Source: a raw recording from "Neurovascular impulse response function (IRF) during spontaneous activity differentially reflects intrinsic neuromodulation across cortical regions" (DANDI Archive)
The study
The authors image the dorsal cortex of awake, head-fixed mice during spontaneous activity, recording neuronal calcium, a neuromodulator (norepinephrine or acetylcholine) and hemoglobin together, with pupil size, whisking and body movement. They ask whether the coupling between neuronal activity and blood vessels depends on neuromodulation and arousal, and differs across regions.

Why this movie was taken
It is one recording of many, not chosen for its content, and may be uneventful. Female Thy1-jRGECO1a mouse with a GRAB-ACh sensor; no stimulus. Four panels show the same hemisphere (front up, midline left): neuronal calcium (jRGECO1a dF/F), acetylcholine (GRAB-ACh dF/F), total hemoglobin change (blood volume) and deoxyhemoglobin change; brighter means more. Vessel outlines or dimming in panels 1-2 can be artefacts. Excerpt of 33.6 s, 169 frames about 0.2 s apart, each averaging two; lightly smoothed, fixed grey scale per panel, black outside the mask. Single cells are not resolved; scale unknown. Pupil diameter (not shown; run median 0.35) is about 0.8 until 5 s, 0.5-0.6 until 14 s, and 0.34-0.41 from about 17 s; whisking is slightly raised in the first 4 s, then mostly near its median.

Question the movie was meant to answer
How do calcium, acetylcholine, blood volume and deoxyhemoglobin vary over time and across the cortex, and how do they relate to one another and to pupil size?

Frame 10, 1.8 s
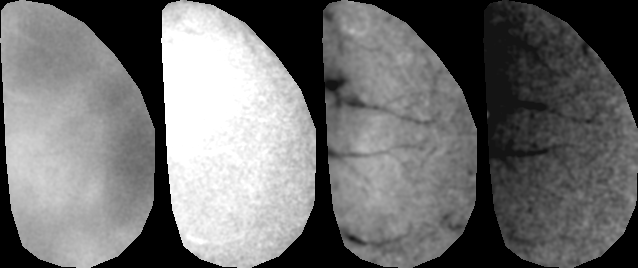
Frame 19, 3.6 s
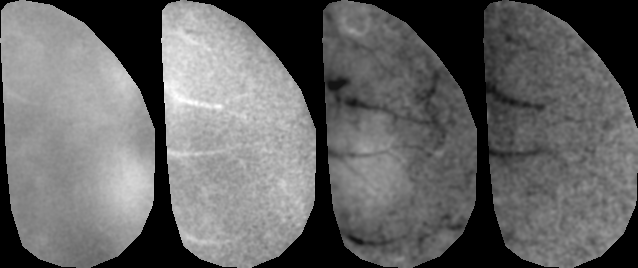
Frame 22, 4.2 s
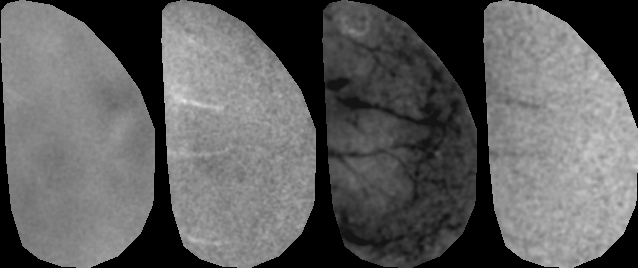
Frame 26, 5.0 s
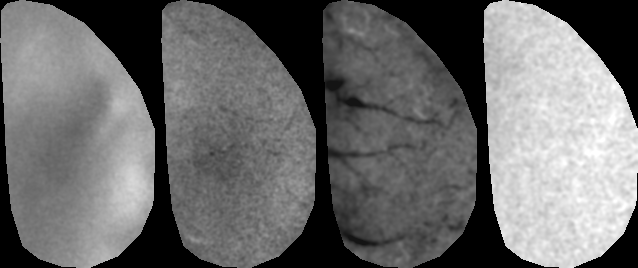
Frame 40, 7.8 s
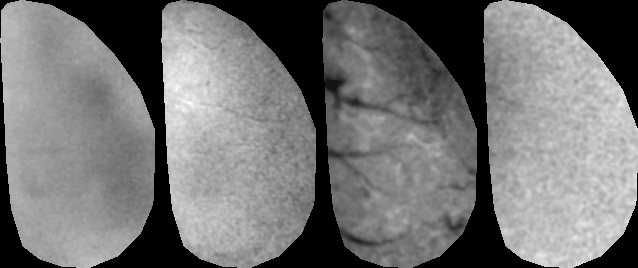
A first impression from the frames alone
Oxygenation and blood volume uncouple in opposite ways in the aroused and quiet states. Seen: with a wide pupil, deoxyhemoglobin falls below the scale frontomedially by 1.8 s while blood volume barely changes. With a small pupil, posteromedial volume rises past the scale at 18.0-18.2 s while deoxyhemoglobin falls only modestly. At 8.4 s, too, central and posterior cortex fill most while frontomedial cortex clears most. Established: volume and oxygenation need not scale together, and in other mouse work breathing can raise cortical oxygen without local dilation. Inference: the early washout may come from faster flow, systemic pressure or better arterial oxygenation, not from the local dilation seen later.

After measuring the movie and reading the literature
Brain-wide oxygen waves add to local dilations
In six short recordings from five resting mice, cortex-wide swings of blood oxygenation that come with little extra blood run alongside local, blood-filling dilations; the two can overlap in the same moment, so they are not opposite modes of an alert and a quiet brain.

What could not be tested comes first. Breathing, heart rate and flow were not recorded, so the cause of the washout is open; pathlengths cannot be re-estimated from processed movies; and the source paper's full text was not found.

The first reader saw oxygenation and volume out of step and proposed opposite couplings in the aroused and quiet brain. The mismatch is real; the opposition fails its test.

With a wide pupil, deoxyhemoglobin falls about 4 uM across the whole hemisphere within two seconds while volume rises about 1 uM. Frontomedial cortex looks special because it starts lower, clips first and gains least volume. With a small pupil, posteromedial volume climbs 5 uM after strong local calcium, and deoxyhemoglobin there falls 3.3 uM. In that same event frontomedial deoxyhemoglobin falls 2.2 uM with no real change in volume. Counting all movies with pupil traces, volume-poor washout was commoner at small pupil in 3 of 5, and both patterns shared frames in 5 of 5. The original comparison changed region and state together.

Two modes that add fit better. In 6 of 6 movies (five mice) the hemisphere-wide part changes deoxyhemoglobin by 1.9-2.6 uM per uM of volume, the local part by 0.4-0.7, within one frequency band and after noise correction, with non-overlapping intervals. Washout is vein-weighted in held-out events in 6 of 6, as faster flow or better-oxygenated blood would give (inference). Less clean evidence: zero-lag correlations are weak, and in two movies an uncorrected local estimate was steep.

Could processing make this? Display clipping shaped the impression, not the regional means. Pixel noise, unequal frequencies, lamp drift and measured motion do not explain it. A fixed unmixing error could rescale slopes but not give the same pixels different directions (-3.06 and -0.64). Short excerpts from pupil-variable half-runs limit generality.

Nearest known work is PMC4922613, which split volume signals into local and pupil-linked global parts; PMC6893036 showed cortex-wide, breathing-linked oxygenation, without frontal volume rise. What is added is the different oxygenation per volume of the two parts at rest.

A tentative extra: with volume amplitude held, the global oxygenation swing was larger at wider pupil in 5 of 5 movies from four mice. Simpler tests were clear in only 3 of 5, 2 of 15 matched bins disagree, and it was found after looking. Whole runs with breathing and flow would decide it.

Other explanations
1) Opposite regimes set by arousal (original title). For: in main washout is commoner at wide pupil (0.076 against 0.015 of block-frames). Against: 3 of 5 movies go the other way, and both patterns share frames. About 4%.
2) Unmixing or pathlength artefact. For: HbT and HbR come from two wavelengths in this kind of system (525 and 625 nm), so absolute slopes depend on it. Against: the same pixels show different HbR/HbT directions; one fixed linear re-mixing of a single signal cannot do that (inference). Re-estimation itself needs raw reflectance, not available. About 5%.
3) Lamp drift: against, vein-weighting in held-out events, 6 of 6. Motion: vessel-pattern shift median 0-0.5 px, 95th percentile 0.1-1.0 px (0.1 in main; 1.0 in rec_16124030); fixed vessel patterns bias this estimate towards zero. About 3%.
4) Breathing-driven arterial oxygen as sole cause. Published; lagged HbT coupling argues against sole cause. About 20%.
5) Display clipping: explains part of the impression, not regional means.
6) Lower oxygen use: not testable; calcium does not fall in 0.6-2 s.
7) Regression noise or unequal frequency content: tested, rejected.

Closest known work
Nearest: PMC4922613 (opened in passages): hemodynamics in awake mouse cortex as a global plus a local component, global one tracking pupil. Differs: single 530 nm wavelength (volume), visual/posterior cortex, no oxygenation.
PMC6893036 (opened in passages): cortex-wide oxygenation rise with locomotion, including frontal cortex without volume rise, persisting with vasodilation blocked, linked to breathing also at rest. Differs: locomotion-triggered; no simultaneous calcium imaging or pupil in passages read.
Left as new: different HbR-per-HbT slopes for the global and local parts at rest, and the tentative pupil dependence of the global one. Neither was in the passages read; the search was limited.
Others: PMC8282088 (passages; 0.1-0.3 Hz tissue oxygen, largely non-neuronal, electrodes). PMC10592480 (passages; calcium, hemoglobin and pupil, connectivity by arousal). PMC11177117 (passages; apparently same kind of system). PMC7758068 (abstract only; sleep).

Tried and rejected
Measurements against my reading: zero-lag global correlations are weak (r -0.20 to -0.57) and only become strong with the lag chosen to maximise them, though they exceed a shift null given the same choice. Global level against pupil: HbR -0.51 in main, -0.02 to -0.61 elsewhere; HbT of mixed sign, so no common tonic rule. Zero-lag local TLS slopes overlap global values in two movies (-2.65, -3.24); the noise-corrected estimate replaced TLS, which is unstable. Event ratio against pupil, pooled: weak, not relied on. Spatial mean replaced by median so that the posterior event does not leak into the global signal; contrast survived. Venous dimming in HbT as an unmixing error: vein and flank similar, no strong sign. Main-movie frequency peak differs with filtering (0.21 Hz); no frequency claim is made.

